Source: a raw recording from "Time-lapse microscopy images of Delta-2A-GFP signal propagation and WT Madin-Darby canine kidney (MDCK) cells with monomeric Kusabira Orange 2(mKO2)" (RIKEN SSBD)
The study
The authors engineered cultured cells with a synthetic cell-to-cell positive feedback loop. By design, Delta on one cell activates Notch on a touching cell, which then makes Delta together with a GFP reporter (Delta-2A-GFP). The Notch response was amplified with a transcriptional cascade and Lunatic fringe.

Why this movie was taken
It is the control among three recordings. Circuit cells are mixed with mKO2-labelled wild-type MDCK (dog kidney epithelial) cells in place of mKO2-labelled Trigger cells, which are inferred to present Delta constantly. Green is GFP, reporting Delta expression from the circuit; magenta is mKO2, marking wild-type cells. Channel identities are inferred from the title and colour planes. One field, 97 frames, 20 min apart, 0 to 32 h, 0.8 µm per pixel (about 410 µm across), as listed by the archive; no clock or scale bar is printed. Time since plating and any stimulus time are unknown. There is no transmitted light, so dark areas may hold unlabelled cells. Images are smoothed and background-subtracted, which removes field-wide changes; the brightest cells are saturated, fine green speckle is noise, and brightness cannot be compared between movies.

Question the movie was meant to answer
When circuit cells are mixed with wild-type cells, does GFP appear in circuit cells, and if so where and when relative to the magenta cells?

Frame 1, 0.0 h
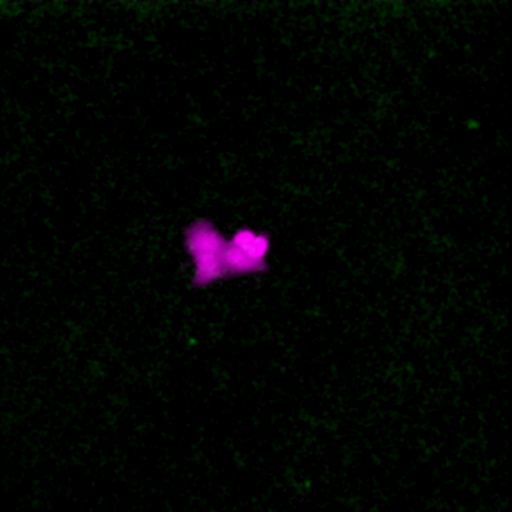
The circuit cells are silent at the start: no cell-shaped GFP signal stands out anywhere, including around the wild-type MDCK island, so the Delta-Notch loop is off or below detection. The few isolated points are smaller than a cell and are more likely debris or noise than circuit cells switching on.

In Notch signalling generally, Delta on one cell pulls on Notch in a neighbour it touches, Notch is cleaved, and its intracellular part enters the nucleus to drive transcription. Here that output is more Delta, made with GFP, so an activated cell should become a sender for its neighbours. The cascade and Lunatic fringe (which, in other work, sugar-modifies Notch and favours its response to Delta) raise the gain, but high gain also risks letting leaky Delta ignite the loop without a trigger.

The mKO2 cells supply ordinary epithelial contact without engineered Delta. They form one cohesive island about 65 µm across, probably a handful of cells: some spread, others compact, bright and rounded, perhaps dividing, recently divided or loosely attached. Unlabelled circuit cells presumably surround them but cannot be seen. If the loop needs a Trigger cell, GFP should stay off at this border; GFP arising elsewhere would suggest spontaneous ignition.

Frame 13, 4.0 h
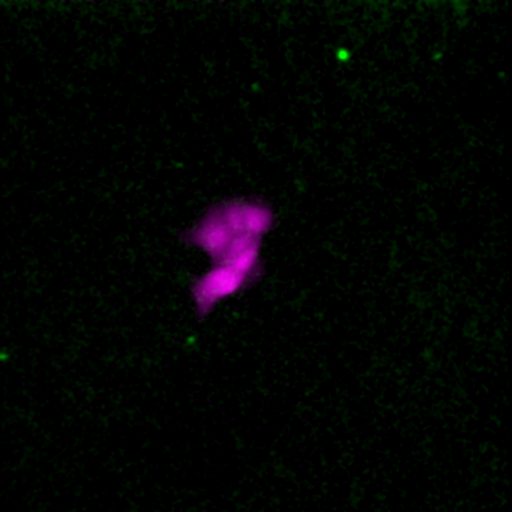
The circuit still shows no contact-driven ignition: after 4 h beside wild-type cells, no GFP-positive cell borders the island. One compact GFP-channel spot, about 130 µm away, has appeared since about 1.3 h, brightened and persisted with little movement. It is only about 10 µm across, smaller than a spread MDCK cell, so it could be a rounded circuit cell with leaky Delta expression, or an autofluorescent dying cell or debris. Spread to neighbours would favour the loop, and none is visible.

The wild-type cells meanwhile rearrange without scattering. They pull into a compact, bright two-lobed cluster by 1.3 h, then elongate and flatten to roughly 100 µm long. The lobe that spreads most dims, probably because thinner cells hold less mKO2 per unit area. This re-spreading argues against the bright rounded cells being dead. Cadherin adhesion probably holds the island together while actin-driven protrusions reshape it, continually changing which cells could touch at its border.

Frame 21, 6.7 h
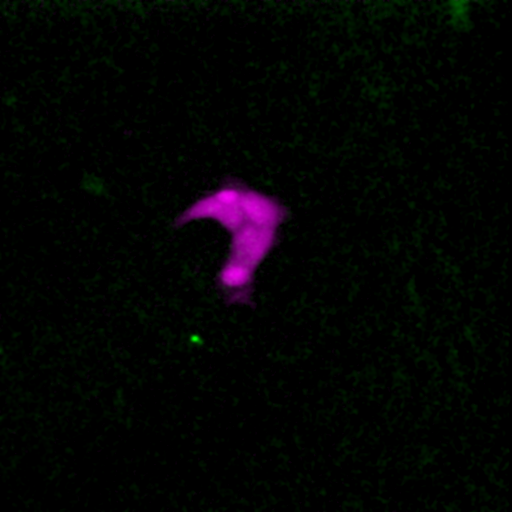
The circuit may be starting to leak on in a few cells, but not at the wild-type border. A faint GFP patch at the field edge strengthens over the interval, and another emerges by 6.3–6.7 h, roughly 75 µm from the nearest wild-type protrusion. Each is diffuse and about 15–25 µm across, closer to a spread cell than the earlier points were. Both remain weak, so low, spontaneous Delta-2A-GFP expression is only a tentative reading. The bright spot suspected at 4.0 h vanishes between 5.0 and 5.3 h, with no GFP left in neighbours. Such abrupt loss suggests detached debris or a dying cell, since GFP usually decays over many hours. The tiny spot nearer the island persists but is too small to be a spread cell.

The wild-type island retracts its tail by 5.0 h, fans out, then bends into a hook by 6.7 h. Actomyosin tension between anchored ends, or an unseen circuit cell pushing in, could produce the concave border.

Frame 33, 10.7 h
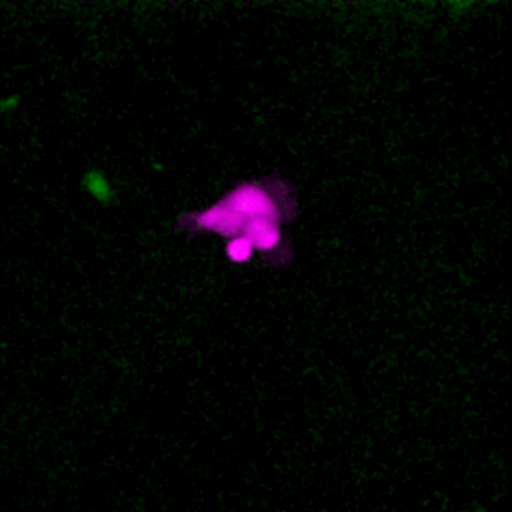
One circuit cell has probably switched on the loop by itself, away from the wild-type cells. The faint GFP patch first suspected at 6.7 h brightens steadily over 4 h while staying in place, about 20–25 µm long and still some 55 µm from the nearest mKO2 protrusion. A gradual rise in a cell-sized patch fits accumulating Delta-2A-GFP better than debris does. Leaky Delta reinforced by Notch feedback is one guess, but leaky transcription alone could give the same ramp: no neighbour has lit up, so relay is unproven. A second weak patch emerges at the field edge, while the earlier edge patch fades, weakening its case as a stable "on" cell. The tiny bright spot also disappears by 10.0 h, consistent with debris.

The wild-type island pinches into two lobes, then compacts, leaving thin lamella-like skirts. Between 10.0 and 10.7 h its trailing lobe rounds into a sphere about 20 µm wide beside another rounded cell, suggesting mitotic rounding or recent division, though detachment is possible. Its border remains GFP-negative.

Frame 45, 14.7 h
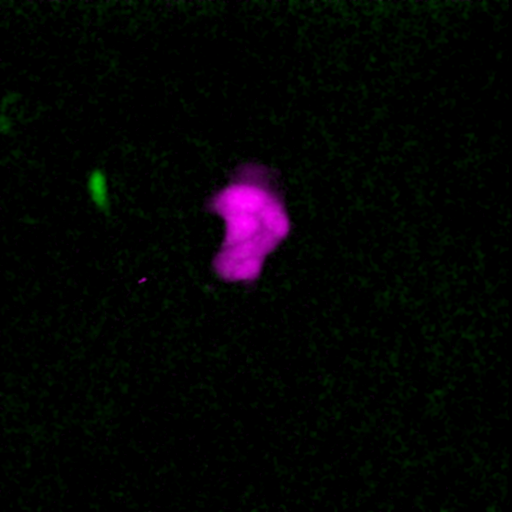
The self-activated circuit cell stays on without contacting labelled wild-type cells: its GFP persists while the gap to the mKO2 island widens from about 50 to 80 µm, mostly because the island withdraws its protrusion. The GFP cell stretches into a spindle about 45 µm long by 14.0 h, then shortens and brightens by 14.7 h. Contraction probably concentrates existing GFP in a thicker cell, so this jump need not mean a burst of Delta synthesis. No adjacent cell lights up, so relay remains unproven. The signal at the field edge becomes a compact spot, then spreads into a faint, partly ring-like patch, perhaps a rounded cell re-flattening, though the edge cuts it off.

The rounded wild-type cell flattens and rejoins the island by 12.7 h, arguing against detachment or death; mitosis is possible, but no division is resolved. The island compacts into a multi-domed cluster at 13.3 h, then elongates and bends, consistent with cohesive cells pulling on one another. Its border is still GFP-negative.

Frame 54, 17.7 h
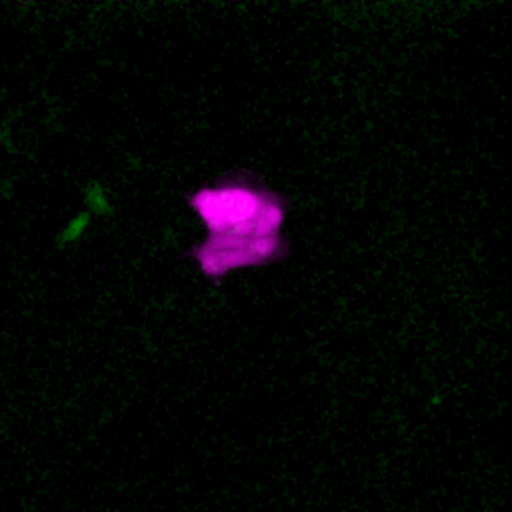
The self-activated circuit cell has probably divided, passing its GFP to two daughters. It gathers into a compact, very bright body at 15.0 h, is bent and two-lobed only 20 min later, then lengthens, pinches at 17.3 h and lies in two separate patches about 30 µm apart by 17.7 h. Rounding followed at once by two lobes fits mitosis near 15.0 h, with the sisters spreading and parting over the next 2.5 h. Both patches are dimmer than the parent, yet their combined GFP is about the same as before division, so the dimming reflects sharing and spreading through flatter cells rather than loss of the "on" state; relay should instead add signal in a neighbour while the sender stays bright. Two overlapping GFP cells moving apart is the main alternative. The edge patch fades toward background.

The wild-type island shortens and broadens: its narrow lower lobe spreads sideways to about 65 µm, revealing dark seams that are probably cell boundaries. Its protrusion comes within about 65 µm of the nearer GFP cell, yet its border remains GFP-negative.

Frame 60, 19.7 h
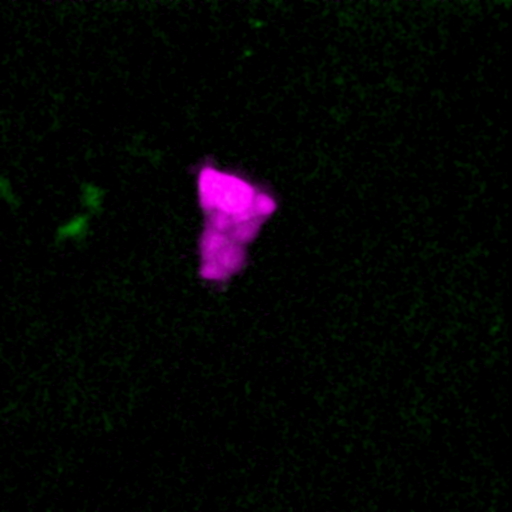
The two GFP-positive circuit cells hold their state without recruiting anyone. They stay about 30 µm apart and their combined GFP stays nearly level over 2 h, as it has since about 13 h, so synthesis roughly balances loss and the drop in brightness at 17.7 h was sharing and flattening. If they are touching sisters, Delta on each could keep Notch active in the other; stable GFP alone would look the same over 2 h. The lower cell stays brighter and becomes more angular. No third cell lights up beside them, so their Delta is probably below the relay threshold so far. A faint patch at the field edge beyond them is clearer by 19.0 h, possibly another leaky cell. Tiny new spots elsewhere are too small to be spread cells.

The wild-type island loses its concave flank as its lower outer corner retracts, mostly from 18.7 h, narrowing that lobe from about 65 to 35 µm. Actomyosin contraction in cohesive cells probably drives this. Its border remains GFP-negative, over 70 µm from the pair.

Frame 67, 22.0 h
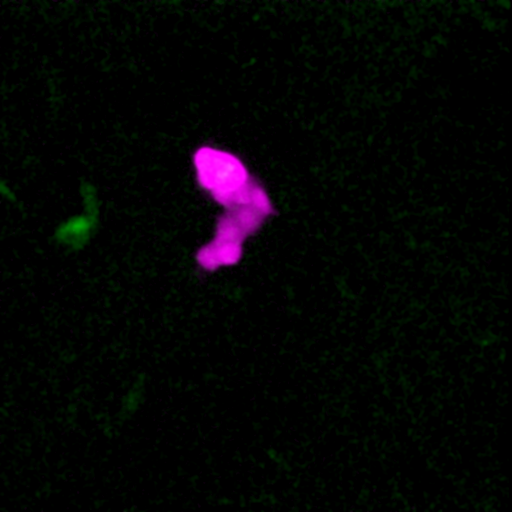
The "on" circuit cells begin to accumulate GFP again, while relay remains unproven. The two patches read as daughters at 17.7 h become continuous from 20.0 h: the upper narrows to a strand, while the lower broadens into a rounder body. Their combined GFP, level until 20 h, rises about 60% by 22.0 h, so the brighter lower body holds more reporter and is not merely thicker. Mutual Delta-Notch signalling between touching sisters would predict such a rise; stronger leaky transcription, or a dim neighbour lighting up beneath the lower body, could also explain it.

A new faint, elongated patch appears from 21.3 h, roughly 100 µm from both the wild-type island and the GFP pair. That isolation suggests another leaky circuit cell rather than a recruited neighbour.

GFP-channel signal also appears inside the island, at about 20.0 h, and by 20.7 h it forms several points about 7 µm wide within the brightest mKO2 lobe. That lobe had been saturated since 15 h without such points, so simple bleed-through from mKO2 is unlikely. A circuit cell lying on or within the lobe, or autofluorescent dying material, is possible. Outside the rim no cell lights up. The island lengthens to 20.7 h and thins to a waist by 21.3 h, then its lower lobe abruptly shortens and brightens between 21.7 and 22.0 h, probably by actomyosin contraction.

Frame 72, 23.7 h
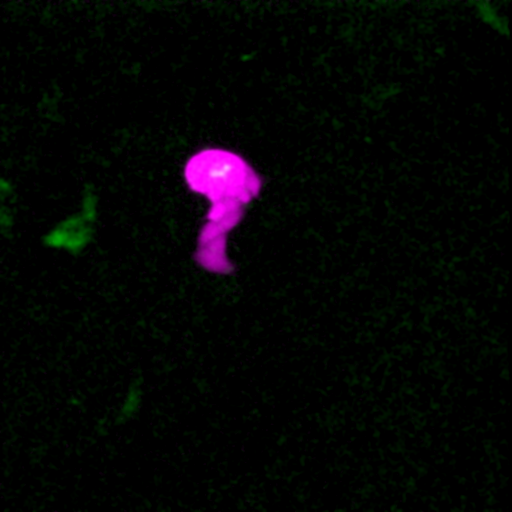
GFP is building up in scattered circuit cells, and near the first pair relay is becoming harder to exclude. At a far corner of the field, over 200 µm from the labelled wild-type island, a new GFP patch about 30 µm long emerges from 22.7 h and strengthens. The elongated patch of 21.3 h persists and sharpens slightly. Their separation favours independent leaky expression or local feedback among unlabelled cells over spread from the GFP pair or wild-type contact. Within the pair, the lower body loses its bright center after 22.3 h and spreads into a triangle about 40 µm wide, so that peak was partly thickening; yet the pair's total GFP keeps rising, by about a third since 22.0 h, so reporter is still accumulating. From 23.3 h a second patch appears at the field edge, only 25–30 µm from the pair. Recruitment by the pair or another cell moving into view would look alike.

The points inside the brightest wild-type lobe gather into two and brighten. The island straightens fastest after 23.0 h: its side protrusion retracts, its upper lobe broadens and its lower end flattens and dims. Middle cells brighten into a compact, seamed block about 28 µm wide by 23.3 h, then elongate. Contraction or mitosis could explain this; no division is resolved. No GFP-positive cell lies outside the border.

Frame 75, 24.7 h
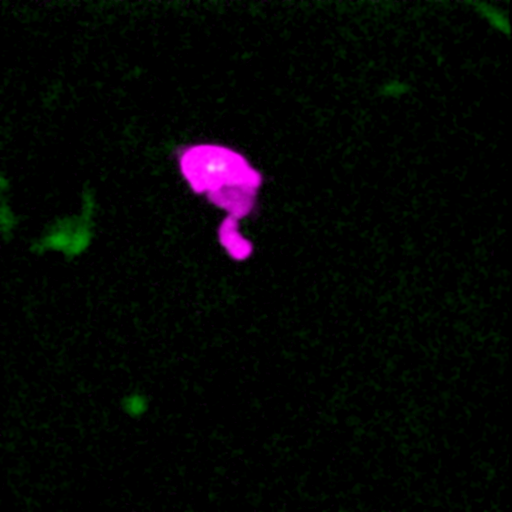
GFP appears at the wild-type border for the first time: from about 24.3 h a very faint patch about 20 µm long lies within a few micrometres of the brightest lobe. It is near the detection limit but persists through 24.7 h. An activated circuit cell touching wild-type cells is likely, though leak in a cell that happens to lie there would look the same.

A leaky circuit cell, the elongated one first seen at 21.3 h, rounds up: over 40 min its GFP gathers from a strip about 35 µm long into a sphere about 18 µm across, then holds that form. Packing into a thicker cell explains part of the brightening, but its total GFP also about doubles between 23 and 25 h, so reporter is accumulating as well. Mitotic rounding is plausible, but loss of adhesion or early death would look similar. A faint patch roughly 115 µm from the island, on the opposite side from the GFP pair, also becomes clearer, possibly another isolated leaky cell. The pair keeps its strand, and its lower body now shows two bright foci, either thick regions of one cell or a further cell.

In the wild-type island, the lower lobe steadily shortens, narrows and brightens behind a waist only about 10 µm wide, while the cells above it broaden and dim. Contraction on one side and spreading on the other, linked by adhesion, could explain this.

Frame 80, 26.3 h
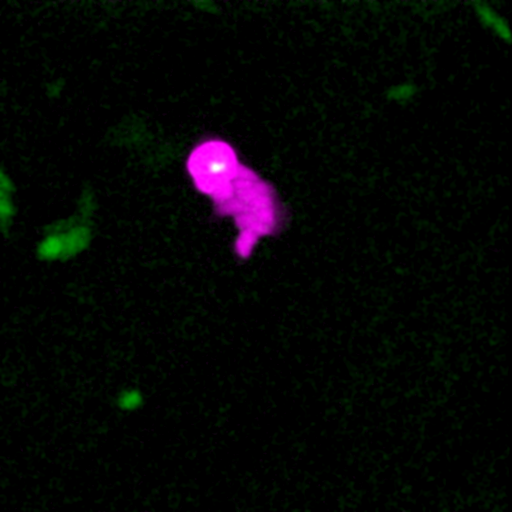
GFP rises in a cell touching the wild-type island and in a second one behind it. The faint patch at the border strengthens and lengthens to about 30 µm, and from about 25.3–25.7 h another emerges beyond it, its center about 40–45 µm from the island. Because the border patch was detectable first, contact-assisted activation with relay outward is possible; independent leak in two neighbours, perhaps sisters, would look alike. The signal inside the brightest mKO2 lobe merges into one compact spot about 9 µm wide and keeps brightening while the area of saturated mKO2 does not grow, which argues against simple bleed-through; dying material or an overlying circuit cell fits better.

The circuit cell at the far corner probably divides: it rounds by 25.0 h, is two-lobed by 25.3 h, then elongates again. The cell that rounded at 24.7 h only changes outline and recompacts, without clear daughters or re-spreading, which weakens mitosis. The pair's lower body retracts its tail and brightens at one end, and its total GFP rises about 30%, more than thickening explains. The edge patches beside it lengthen to about 50 µm.

In the wild-type island, the upper lobe tightens into a 40 µm dome, too large for one typical rounded MDCK cell. The middle cells spread, showing seams, and the waist disappears by 25.3 h as the lower lobe merges with them, consistent with adhesion and contractile tension.

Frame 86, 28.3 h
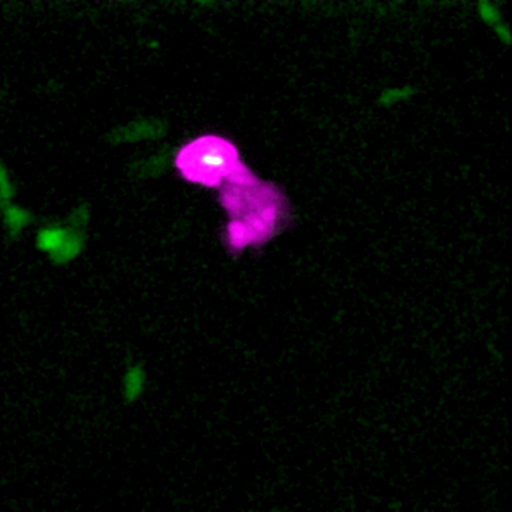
Two GFP-positive circuit cells are now distinct beside the wild-type cells. The faint signal resolves from about 27.0 h into two parallel, elongated patches, about 50 and 35–40 µm long, and their GFP rises two- to threefold over the interval before beginning to level off. The lower one reaches the island's edge, where its signal has been since it was first detectable; the upper lies some 13 µm away. Wild-type contact, mutual Delta-Notch feedback, or shared leakiness in sisters would look alike. The island's dome widens toward the outer cell, closing part of its gap, so that cell's nearness does not show that contact triggered it. The spot within the dome keeps growing and brightening.

The cell that rounded at 24.7 h re-elongates from 27.3 h and dims as it flattens, so mitosis deserves more weight than I gave it at 26.3 h, though no daughters separate; death now looks unlikely. The GFP pair becomes clearly two-lobed and briefly extends a tail, while its total GFP approaches a plateau, about four times its 20 h level. GFP from the field edge reaches within about 10 µm of it as the edge cells brighten; migration, relay or both could explain that approach.

The wild-type tail retracts into its neighbours, whose spreading thins and dims their mKO2.

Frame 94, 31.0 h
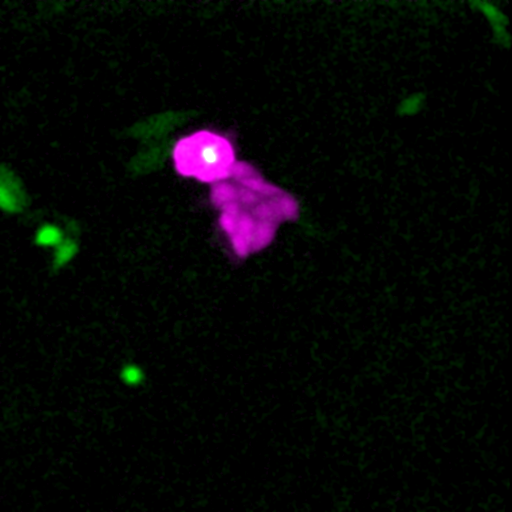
The circuit cells at the wild-type border hold a weak "on" state rather than igniting. Their GFP stays faint and nearly level through almost 3 h of close apposition, although the two patches broaden, lose the clear gap between them and reach over the dome. Continued wild-type contact thus gives no visible boost; if they now touch, mutual Delta-Notch signalling remains possible. The spot inside the dome rounds up to about 14 µm wide, closer to a rounded cell or a ball of dying material than to a speck.

The isolated cell that re-elongated at 27.3 h shortens by 29.3 h, becomes a bright sphere about 16 µm wide by 29.7 h and stays round. Two roundings five hours apart cannot both be normal mitoses, so poor adhesion, stalled division or death is again plausible. Near the GFP pair, the edge cells gain GFP to about 30 h and meet the pair's signal near 29 h before their bright process shortens; a faint bridge persists, so both motility and contact remain possible and relay stays unsettled. The pair's lower body resolves into a compact, bright lobe and a dimmer one, with the faint remnant of the strand beside them, supporting at least two cells. Their total GFP no longer rises.

The wild-type sheet fans out beneath its dome to about 70 µm, extending a side protrusion; a thin pocket at its lower rim fills by 30.0 h as cohesive cells rearrange.

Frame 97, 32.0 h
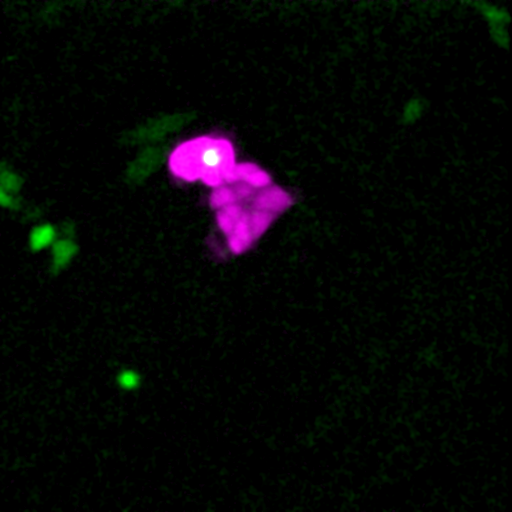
The circuit ends with a few scattered or clustered cells expressing Delta-2A-GFP and no broad wave of activation. The two faint cells at the wild-type border regain a dark gap between them by 31.3 h, so their merging at 31.0 h was transient and gives little support for sustained mutual signalling. They do not brighten clearly as the wild-type dome bulges toward them. Over 32 h the brightest GFP arose away from the island's border, fitting sporadic leak better than activation by wild-type contact, though unlabelled contacts remain hidden and the rounded spot within the dome is unexplained.

The pair's bright and dim lobes separate more clearly, strengthening the reading of two cells, and the faint patch beside them could be a third. The lone sphere has stayed round for over 2 h since 29.7 h, far longer than the 20 min in which the first GFP cell and the corner cell went from round to two-lobed, favouring stalled division, poor adhesion or death. The field-edge cell dims and partly breaks up, perhaps by flattening or leaving view.

The wild-type island extends a thin, dim lamella-like skirt from its lower rim while its side protrusion tapers and a cell beside the dome brightens, probably by thickening.

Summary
By design, Delta on one circuit cell activates Notch in a touching cell, which then makes more Delta together with GFP. Every "on" cell could therefore recruit its neighbours. The circuit is silent at 0 h. One cell, about 55 µm from the wild-type island, gradually accumulates GFP from about 6.7 to 10.7 h and levels off near 13 h. It rounds at 15.0 h, is two-lobed 20 min later and lies in two patches by 17.7 h, probably a division, with its total GFP conserved. That total stays level until about 20 h, then rises about fourfold by 28 h and plateaus. Other cells light up over the same hours: isolated ones from 21.3 h, some at the field edge beside the pair, and two faint ones at the wild-type border from 24.3 h. No relay is demonstrated, but the clustering and the late rise mean local feedback cannot be excluded; sporadic leak, perhaps amplified by contact between circuit cells, is the simplest reading. Meanwhile the wild-type cells stay one cohesive island. They stretch, bend into a hook, and end as a thick dome joined to a flat sheet with visible seams, probably through adhesion and actomyosin tension.

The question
Yes, GFP appears, but in few cells, mostly late and mostly away from wild-type cells. At 0.0 h there is no cell-sized GFP; at 10.7 h the single GFP-positive cell stands well clear of the island. A faint cell is detectable at the border from 24.3 h and a second behind it from about 25.5 h, yet at 32.0 h both remain weak while brighter ones lie farther off. This answers where and when detectable GFP arises. It answers only partly whether wild-type contact activates the circuit: silent circuit cells are invisible, there is one field, and the border cell's GFP was at the border when first seen. In the companion Trigger recording, GFP appears in contact with Trigger cells by about 6.7 h and covers roughly four times the GFP-positive area seen here at 32 h. That contrast, one field each with brightness not strictly comparable, supports engineered Delta as the effective trigger and what is seen here as a weak background.

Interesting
First, GFP rises together in most visible circuit cells after about 20 h, both in the existing pair and in new cells. Migration into view cannot explain the pair's rise. Growing density could increase contact between circuit cells and let leaky Delta feed back; a slow shared rise in leak could do the same. I have moderate confidence in the rise and low confidence in its cause. Varying plating density, with and without a γ-secretase inhibitor to block Notch cleavage, while marking all circuit cells, would test this.

Second, one isolated GFP cell rounds by 24.7 h, re-elongates from 27.3 h and stays round from 29.7 h. Its behaviour is clear; its cause is not. Failed division, poor adhesion or death are candidates. A chromatin marker, a caspase reporter and transmitted light would separate them.

Third, GFP-channel signal inside the brightest mKO2 lobe begins as several points at about 20 h, merges by 26.3 h and is a round spot about 14 µm wide at 32.0 h. Simple bleed-through is unlikely: the lobe was saturated from 15 h without it, and equally saturated mKO2 in the Trigger recording shows none, although saturation hides any still brighter spot. A circuit cell lying on or inside the dome, where it would touch wild-type cells, or autofluorescent dying material fits better. Confocal sections, an mKO2-only control and a death marker would decide.

